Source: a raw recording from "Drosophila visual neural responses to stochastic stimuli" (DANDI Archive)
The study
The authors image neurons of the motion-detection circuit in the optic lobe of living fruit flies viewing visual stimuli. They alter ion channel expression in single cell types to ask how the timing of excitatory and inhibitory inputs relates to the speed tuning of the direction-selective T4 and T5 cells.

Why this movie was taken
It is one of many recordings in the collection, from a female control fly with no manipulation listed (label Tm3_GC6f). Tm3 neurons, excitatory medulla inputs to T4, express GCaMP6f, which brightens as calcium rises. Two-photon imaging, 930 nm excitation; one grayscale fluorescence panel. The clip is an excerpt (raw frames 1265-2044 of 10105), 4 raw frames averaged per movie frame, about 0.31 s apart, 0 to 59.69 s, assuming the stated 13 Hz rate (the series header says 3 Hz, taken to be an error). Brief responses may be blurred by averaging. Contrast is fixed; 1 px smoothing; scale and orientation not recorded. Stimulus content and times are not stored. The stored frames appear already motion-corrected; black margins, jumps and residual motion may remain. Horizontal stripes or uniform flicker are probably stray stimulus light. The clip was not chosen for its content and may be uneventful.

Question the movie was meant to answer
How does calcium in Tm3 neurons of an unmanipulated fly vary over time during a visual stimulus session, and where in the field?

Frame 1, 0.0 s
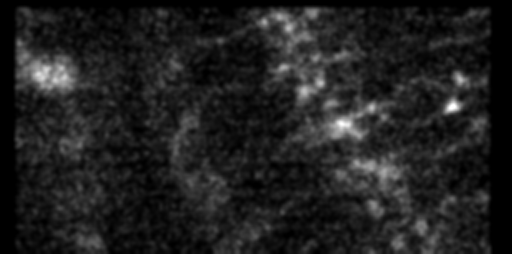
Tm3 neurons carry the brightness-increment (ON) signal inward through the fly's optic lobe. From other work, their dendrites in the outer medulla collect input, notably from L1, and their axons run down the columns to arborize in the deep medulla (M9-M10), where they excite T4 dendrites with acetylcholine, before continuing to the lobula. T4 compares this fast excitation with differently timed inputs, including inhibition, to compute motion direction, so Tm3 timing helps set its speed tuning. Each Tm3 responds to light in its own patch of visual space; GCaMP6f reports the resulting calcium entry, and this control fly gives the unmanipulated baseline.

Here the Tm3 processes form an oblique band of bright clumps, probably arbors of neighbouring columns within one medulla layer, with thin, dim neurites running roughly parallel away from it, probably axons. A compact varicosity among these neurites is especially bright. Beyond the band lie a faint arc and a bright patch at the far edge, perhaps the lobula branch or other labelled tissue; their identity is uncertain. The arbors differ in brightness, but one frame cannot separate higher calcium from more indicator or denser membrane, so whether any column is currently responding remains open.

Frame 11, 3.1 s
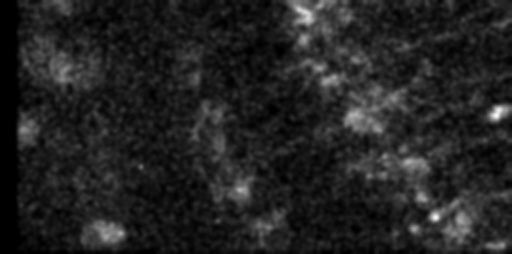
The Tm3 arbors show no calcium event that can be separated from movement of the living brain. The tissue drifts sideways, and the focal plane probably passes through different depths. In the large arbor midway along the band, a neurite leading into it is sharp at 0.6 and 1.5 s, blurred at 0.9 and 2.2 s, and replaced by a rounder, dimmer clump by 3.1 s. Calcium entry would brighten an arbor while leaving its branches in place, whereas here different branches come and go. Muscle contraction or gut movement in the fly could displace the optic lobe this way, though neither is visible.

By 3.1 s the faint arc has resolved into separate clumps. At the far edge one patch dims while another, lower down, brightens and becomes compact. These opposite changes could hide local responses, but coming with new shapes they more likely reflect different processes entering focus. The separate far-edge patches might be Tm3 terminals in the lobula, still a guess.

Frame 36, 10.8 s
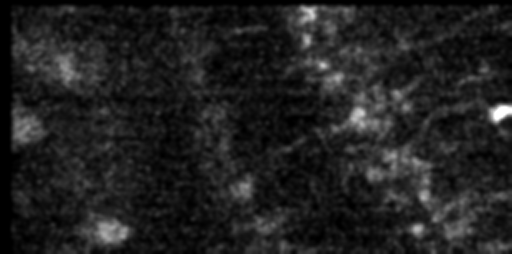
The Tm3 arbors show their first probable calcium response, a shared rise lasting about 5 s. Between 3.7 and 4.6 s the mid-band arbors and the arc more than double in brightness, while the lower far-edge patch gains only about 30%. They stay raised until 9.5 s, with brief dips at 5.2 and 6.8 s. A wide-field stimulus driving many columns together would look like this. Neurites soften at 6.8 s, so that dip may be partly defocus.

The arbors then fall quickly. From 9.5 to 9.8 s the arc and the lower mid-band arbor lose about a third of their signal while the lower far-edge patch holds steady, which fits calcium clearance. Movement in depth follows: by 10.8 s the tissue has shifted, the mid-band arbors are dimmer and broken up, and the varicosity, weak at 8.3 s, is intense. Much of the band again resembles 3.1 s, suggesting a reversible displacement rather than bleaching or damage.

Thin neurites now span part of the gap between band and arc, so the arc is probably another arbor layer along the same Tm3 axons.

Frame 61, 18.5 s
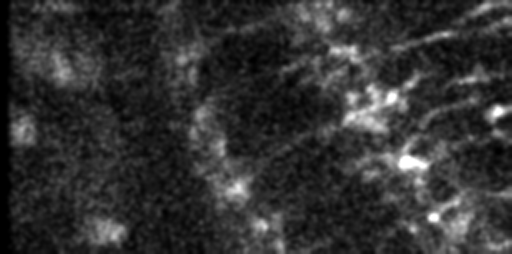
The Tm3 arbors stay low for several seconds and then rise together again, probably in calcium. Between 10.8 and 16.9 s band and arc remain well below their earlier level, and the band softens and dims at 13.2 and 16.0 s, so movement in depth continues. At 17.2 s the mid-band arbors and the arc brighten by about 40-50% within one frame while the lower far-edge patch hardly changes. They climb further by 18.5 s, to about the level of the first response. The fairest comparison is 14.8 s with 18.5 s: the same curved neurite enters the same mid-band arbor, yet both are much brighter at the later time. An ON stimulus depolarizing Tm3 cells in several columns, and opening voltage-gated calcium channels along their processes, could do this.

From 14.8 to 18.5 s the lower far-edge patch gains about a third and the arbors 55-80%, so more than a uniform light change is involved. That patch had halved near 16.5 s and then recovered, however, so returning focus inflates the climb and the size of any calcium rise is uncertain. The arc brightening with the band fits its being a second arbor layer of the same cells, without proving it.

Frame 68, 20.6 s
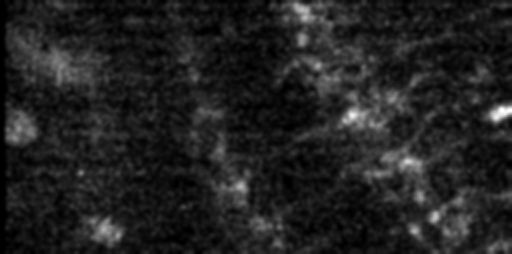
The Tm3 arbors lose the shared brightening seen at 18.5 s, as expected if calcium is being pumped and buffered back toward rest. The fall is not smooth. Band and arc dip sharply at 19.1 s, rebound at 19.4 s almost to their peak, then drop through 19.7 and 20.0 s and are low by 20.6 s. The rebound could be a second response to a fluctuating stimulus. The final fall comes about 10 s after the one near 9.5 s, a hint of regular drive, although two events cannot establish a rhythm.

Between 19.4 and 20.6 s the arc loses nearly 40% and the paired bright clumps in the upper mid-band arbor lose more than half, while the lower far-edge patch loses about 15%. Neither bleaching nor a uniform loss of light explains that contrast, which strengthens the case that arc and band belong to the same cells. The varicosity stays intense; it may carry more indicator or steadily higher calcium, or belong to another cell.

Movement in depth still contributes: the lower mid-band arbor changes from a compact, intense body into separate dim branches, and its curved neurite breaks up, so the size of the calcium fall remains uncertain.

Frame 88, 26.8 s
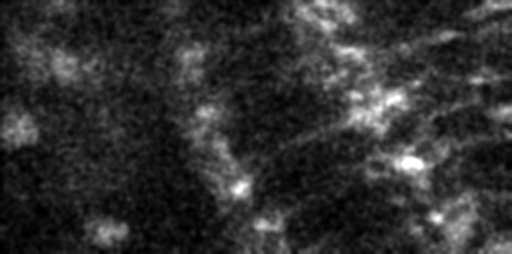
The Tm3 arbors stay mostly low for about 6 s and then show another strong shared rise that fits a calcium response well. Small bumps reach band and arc at 20.9, 23.1 and 23.7 s, and a brief peak comes at 24.3 s, when both gain about 40% and the lower far-edge patch about 15%. That peak lasts one frame and follows a sideways shift, so its cause is uncertain. By 25.2 s band and arc reach their dimmest state so far, but the upper far-edge patch dims too, so movement shares in that trough.

At 25.8 s the parallel neurites are crisp while the arbors are still dim. Between 26.2 and 26.5 s the mid-band arbors and the arc brighten by about 75% within one frame and stay high at 26.8 s, while the lower far-edge patch gains about 30% and then slips back, so focus alone is unlikely to explain the step. An ON input probably depolarized several columns together, admitting calcium along each axon; matching rises in arc and band again suggest two arbor layers of the same cells.

The varicosity leaves the field at 23.7 s as the brain shifts sideways, and is weak at 25.8 and 26.8 s, probably from movement in depth.

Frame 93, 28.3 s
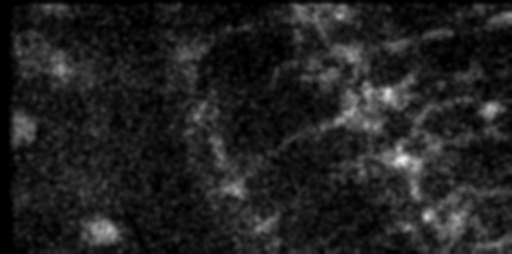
The Tm3 arbors go through another rapid calcium cycle, the clearest so far. Band and arc dim together by 27.1 s and stay low at 27.4 s, rise by 27.7 s, remain high at 28.0 s, then fall again at 28.3 s. The neurites stay crisp at 27.4 and 28.3 s while the arbors dim, and the lower far-edge patch barely changes, so defocus or a uniform light change is a poor explanation. Small shifts still alter fine branches, so the amplitude remains uncertain.

Changes within about 0.3 s fit GCaMP6f following brief depolarizations, with calcium cleared quickly between them. Peaks about 1 s apart suggest fluctuating ON input shared across columns, though the stimulus is unknown.

A thin neurite now runs almost unbroken from a mid-band arbor to a bright arc clump, notably at 27.1 and 28.0 s. With their matched timing, this is the best evidence yet that one Tm3 axon supplies both layers.

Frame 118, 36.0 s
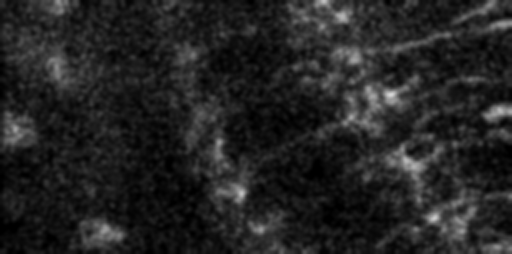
The Tm3 arbors go through one more shared calcium peak and then enter a long low spell. At 28.9 s the mid-band arbors, the neurites and the arc are all bright, the arc having gained more than half since 28.3 s while the lower far-edge patch dims slightly. By 29.5 s the arc is already falling while the lower mid-band arbor is still intense, so the two layers do not decline in step. Both are lower by 29.8 s. Similar falls came near 9.8 and 19.7-20.0 s, so calcium now seems to be released from a raised state about every 10 s, which suggests a regularly repeating stimulus.

From 29.8 to 34.8 s band and arc stay low. The lower far-edge patch keeps near its usual brightness for most of this, so calcium nearer rest probably contributes. Movement does too: arbor branches rearrange and nearly everything blurs by 34.8 s, so the depth of the fall cannot be read.

By 36.0 s the former layout returns and long neurites are crisp. The arc and the paired clumps of the upper mid-band arbor have partly recovered, while the lower mid-band arbor is still dim and shows a loop of thin branches. The neurite linking band and arc reappears, supporting their connection. The varicosity is now elongated along the neurites' direction, perhaps a swelling on one of them.

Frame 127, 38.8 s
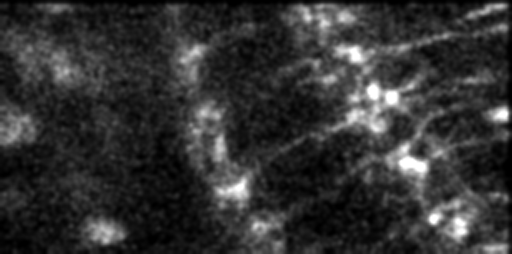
The Tm3 arbors enter another spell of raised calcium, with band and arc again closely matched. Both climb to a peak at 36.9 s, dip at 37.2 s, are bright at 37.8 s, dim sharply by 38.2 s, and rise by 38.8 s to the strongest shared peak so far. The arc more than doubles over that last 0.6 s while the lower far-edge patch gains about 45%. The paired swellings in the upper mid-band arbor and the loop in the lower one persist through these cycles, so calcium clearance and re-entry explain most of the change better than a new focal plane. Much is soft at 37.2 and 37.5 s, so that dip may include movement in depth. Neurites sharpen and the far-edge patches gain at 38.8 s, so focus probably inflates the last peak.

Within the lower mid-band arbor, the base of the loop looks far brighter than its branches, but it was brighter before the rise as well. From 38.2 to 38.8 s the base gains about 2.2-fold and an adjoining branch about 1.8-fold, so much of the contrast probably reflects more indicator or denser membrane there. This qualifies the 20.6 s note: an apparent change between a compact body and thin branches can come partly from calcium, not just movement.

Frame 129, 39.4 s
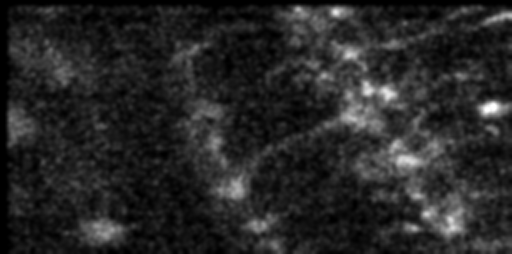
The Tm3 arbors probably let calcium fall again after the 38.8 s peak, although movement of the brain makes the size of the fall uncertain. At 39.1 s the arc and the base of the lower mid-band arbor have lost only about 15-20%, and one of the paired swellings in the upper mid-band arbor has not dimmed at all. By 39.4 s all of them are down by roughly 30-40%. The small difference in timing could mean that columns viewing different points in space recover at slightly different times, but the curved neurites at the lower arbor also break up by 39.1 s, so its earlier fall may be partly a change in depth.

The neurite linking band and arc gives the best control: at 39.4 s it remains traceable and about as bright as at 38.8 s while the arbors at both its ends are dimmer, which favours calcium clearance over defocus there. It now curves into the lowest bright arc clump, strengthening the case for one axon supplying both layers. The lower far-edge patch also loses about a quarter of its brightness from 39.1 to 39.4 s, so a general dimming accounts for part of the fall. The varicosity stays bright, though movement makes it a poor reference.

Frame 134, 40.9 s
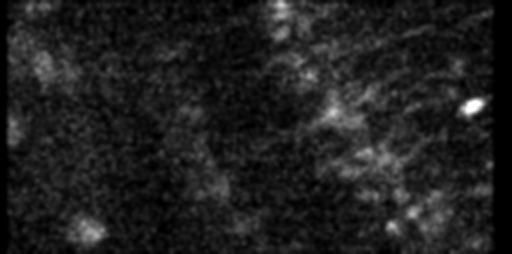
The Tm3 arbors probably complete their fall toward resting calcium by 39.7 s. The paired swellings and the lower mid-band arbor are much dimmer, while thin branches entering the lower arbor are sharper than at 39.4 s. Sharp branches with dim arbors favour calcium clearance over simple defocus, although the rearranged branches show that the plane also changed.

The band shows no strong shared rise through 40.9 s, so the arbors stay low longer than in the roughly 1 s cycles near 28 s. Weaker ON drive is a possible reason, but the stimulus is unknown.

The arc's further fading is less informative. The neurite linking it to the band persists at 40.0 and 40.3 s, then breaks up by 40.6 s and is largely lost by 40.9 s, suggesting the connecting axon and arc are leaving focus. The varicosity dims at 40.6 s and recovers 0.3 s later as the brain shifts, again more like movement than calcium. The lower far-edge patch stays nearly steady.

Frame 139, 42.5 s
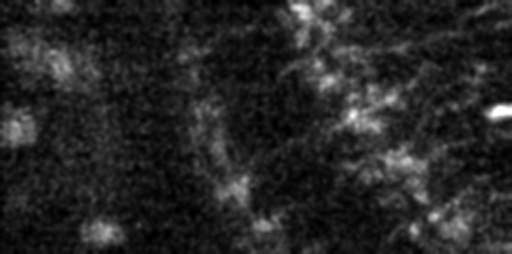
The Tm3 arbors first undergo another movement in depth and then probably a modest calcium rise. At 41.2 s band, neurites and lower far-edge patch all blur, and the varicosity breaks into two dim swellings. By 41.5 s it is intense again, weak at 41.8 s, then bright and elongated by 42.5 s. Such reversals alongside shifting tissue point to the plane crossing it at different depths, not to calcium.

The arc re-emerges from 41.8 s as a nearly continuous chain of clumps, and the neurite linking it to the band is faintly traceable again by 42.5 s. This supports the view that its earlier fading was loss of focus, and the chain fits terminals of neighbouring columns in one layer.

Between 42.2 and 42.5 s the layout changes little, yet the lower arc clumps and several band arbors brighten while the far-edge patches do not. Shared calcium entry is plausible, but the sharpening neurite means better focus contributes, and the rise is weaker than at 38.8 s.

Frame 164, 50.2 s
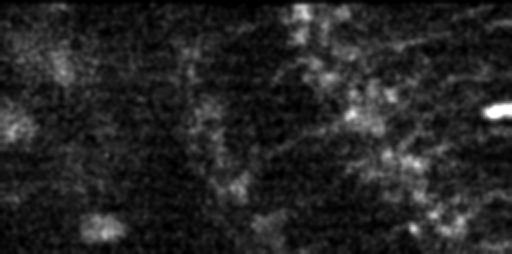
The Tm3 arbors pass through another spell of raised calcium lasting about 5 s, and end it at low calcium. Band and arc are dim at 43.4 and 44.3 s, then brighten steeply: from 44.3 to 44.9 s the arc nearly triples while the lower far-edge patch gains about 30%, and a nearly continuous neurite joins the two layers. The arbors ease between 46.2 and 47.1 s although the neurites are crisper, which favours partial calcium clearance. They rise together a second time at 47.7-48.0 s, so input probably fluctuates within the spell. Softening at 48.9 s comes with altered shapes and probably reflects movement in depth.

The spell ends between 49.5 and 49.8 s, when arc and lower mid-band arbor lose about a quarter while the lower far-edge patch does not dim. Comparable falls came near 9.8, 19.7-20.0, 29.8 and 39.7 s, so the arbors are released about every 10 s, as a stimulus repeating on a fixed schedule would do. At 50.2 s the linking neurite is clear, yet the arbors are low and the lower far-edge patch is not. The varicosity is intense at 42.5 and 50.2 s but weaker when the paired swellings are prominent, so the two probably lie at different depths, and the brain may shift slightly along with these spells.

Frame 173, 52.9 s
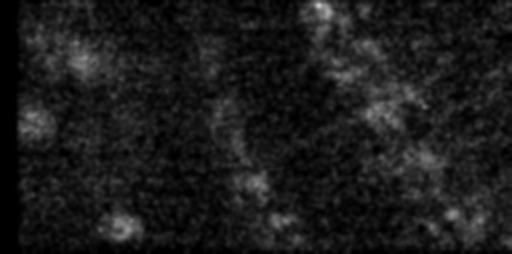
The Tm3 arbors give no convincing shared calcium rise here, because movement of the brain dominates. The band keeps its layout through 51.1 s, then its fine branches blur at 51.7 s. The mid-band arbors regain brightness by 52.0 s and keep it at 52.3 s, but small swellings appear beside the varicosity while the arc stays weak and the linking neurite is not traceable. A response restricted to the band is possible, but these changes more likely mean a new depth has come into focus.

By 52.9 s the tissue has shifted sideways far enough to carry the varicosity out of the field. The band dims and its neurites dissolve, while the lower arc clumps brighten. If both layers belong to the same axons, such opposite changes point to a plane favouring the arc rather than calcium clearance. The lower far-edge patch now resembles a ring around a dark centre. This could be a terminal around an indicator-poor core or a cell body around its nucleus, so calling it a lobula terminal remains unsafe.

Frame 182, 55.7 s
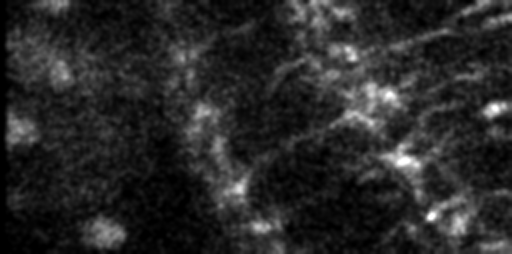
The Tm3 arbors remain at low calcium until about 55 s and then probably begin another strong shared rise. The varicosity re-enters the field at 53.5 s and the neurite linking band and arc reappears, so the early recovery is mostly movement. Arc and band change little between 53.2 and 53.8 s and dim at 54.2 s, when the far-edge patches fade too, so no response can be claimed there.

At 55.1 s band and arc sink to about half their average brightness, with the neurites still traceable but the far-edge patches also somewhat dim. They then climb quickly: between 55.1 and 55.7 s the arc and the lower mid-band arbor increase more than 2.5-fold while the lower far-edge patch gains about 30%. The lower arbor is already an elongated bright body at 55.4 s and becomes intense within 0.3 s. ON-driven calcium entry across columns fits, and it follows about 5 s at a low level, as earlier raised spells did. Sharper neurites mean focus inflates the rise.

At 53.8 and 54.8 s the varicosity and paired swellings are visible together at moderate brightness, which weakens my 50.2 s inference that they lie at different depths. The lower far-edge patch has lost its dark centre, so its ring does not establish a cell body.

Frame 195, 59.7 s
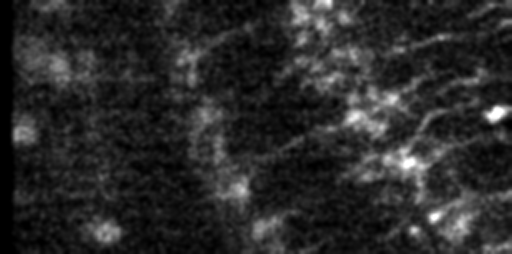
The Tm3 arbors stay in a raised calcium state until the last frames, with repeated brief peaks shared by band and arc. After 55.7 s they dip slightly, peak at 56.3 s, when the lower mid-band arbor is a saturated, compact body, and dim by 56.9 s while the lower far-edge patch changes little. They rise again at 57.2 and 58.2 s, the second time to about the 56.3 s level, and dip once more at 58.8 s. Peaks roughly 1 s apart fit depolarizations driven by a fluctuating input, with calcium cleared quickly between them.

The clearest event comes last. From 59.1 to 59.4 s the arc gains about 55% and the lower mid-band arbor about 40%, to the brightest state that arbor reaches in the movie. The layout barely changes, the linking neurite stays traceable and the lower far-edge patch does not brighten. By 59.7 s the arc has lost nearly a third with the same layout and crisp neurites. Focus explains neither step well, so this is strong evidence for calcium entering and leaving both layers within about 0.3 s.

This fall begins about 10 s after the one at 49.8 s. Over the minute the arbors show repeated, reversible, shared fluctuations with no obvious lasting decline. Without stimulus times, none can be tied to a particular ON event.

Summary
Tm3 neurons carry ON signals inward through the optic lobe. From other work, they excite T4 dendrites in the deep medulla, probably with acetylcholine [PMC5435463], and continue to the lobula; light-driven depolarization opens calcium channels, and GCaMP6f reports the calcium.

Here Tm3 processes form a band of column-like arbors and a weaker arc, joined by several thin neurites. This suggests two arbor layers of the same axons, though which layers is unknown.

Band and arc brightened and dimmed together on two time scales. They alternated between raised and low spells about every 10 s, raised near 4.3-9.5, 17.2-19.4, 26.5-29.5, 36-39.4, 44.9-49.5 and 55.4-59.4 s. The ends of these spells were the most regular part, at close to 10 s intervals. Within a raised spell, briefer shared peaks came irregularly, often about 1 s apart, some rising or falling within about 0.3 s. No lasting decline was obvious.

Movement of the brain, especially in depth, repeatedly rearranged the visible branches. It dominated the opening 3 s and 51.7-53.5 s, and the plane also shifted somewhat between raised and low spells, so the size of every rise is uncertain.

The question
The movie answers this largely for timing and place, but not for size. Tm3 calcium probably alternates between raised and low spells, with faster fluctuations inside the raised ones. The paired swellings of the upper mid-band arbor were about 60% brighter in raised than in low spells, and the arc and lower mid-band arbor about 40%. The band's arc-facing fringe hardly followed, and the lower far-edge patch showed no such alternation, so it gives no sign of sharing these cells' activity.

The best evidence for calcium is 26.8-28.3 s, and 59.1-59.7 s, when the arc rises by about 55% and falls again in an almost unchanged layout while the lower far-edge patch stays level.

A visual stimulus on a fixed schedule is the likely driver. Faint horizontal stripes, probably stray stimulus light, strengthened in the low spells with the same period, and two of three other Tm3 recordings, including a control fly, alternate at about 10 s too. Without stimulus times, no peak can be tied to light and no latency given. Depth movement on the same schedule may contribute, although the arc keeps its layout from raised to low spells.

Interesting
1. The 10 s alternation is strong in the arc and mid-band arbors but weak or slightly reversed along the band's arc-facing fringe. Columns may view different parts of the stimulus, or a shift in depth may bring other processes into view. Confidence in the alternation is high, in its uneven spread low. Volumetric imaging with a calcium-insensitive red marker and logged stimulus times would separate these.

2. Band and arc nearly always rise together, but at 29.5 s the lower mid-band arbor is still intense when the arc is already falling. Calcium clearance might differ between layers of one axon, or the arc may have defocused slightly. Confidence is low. Sparse labelling with fast imaging of both layers of one cell would test it.

3. The varicosity does not follow the arbors' fast cycles, and is on average about 20% brighter in their low spells. A slight movement in depth with each spell could do this, or it could belong to another cell. Confidence is low, because movement carries it in and out of view. A structural marker and tracing to its parent cell would identify it.

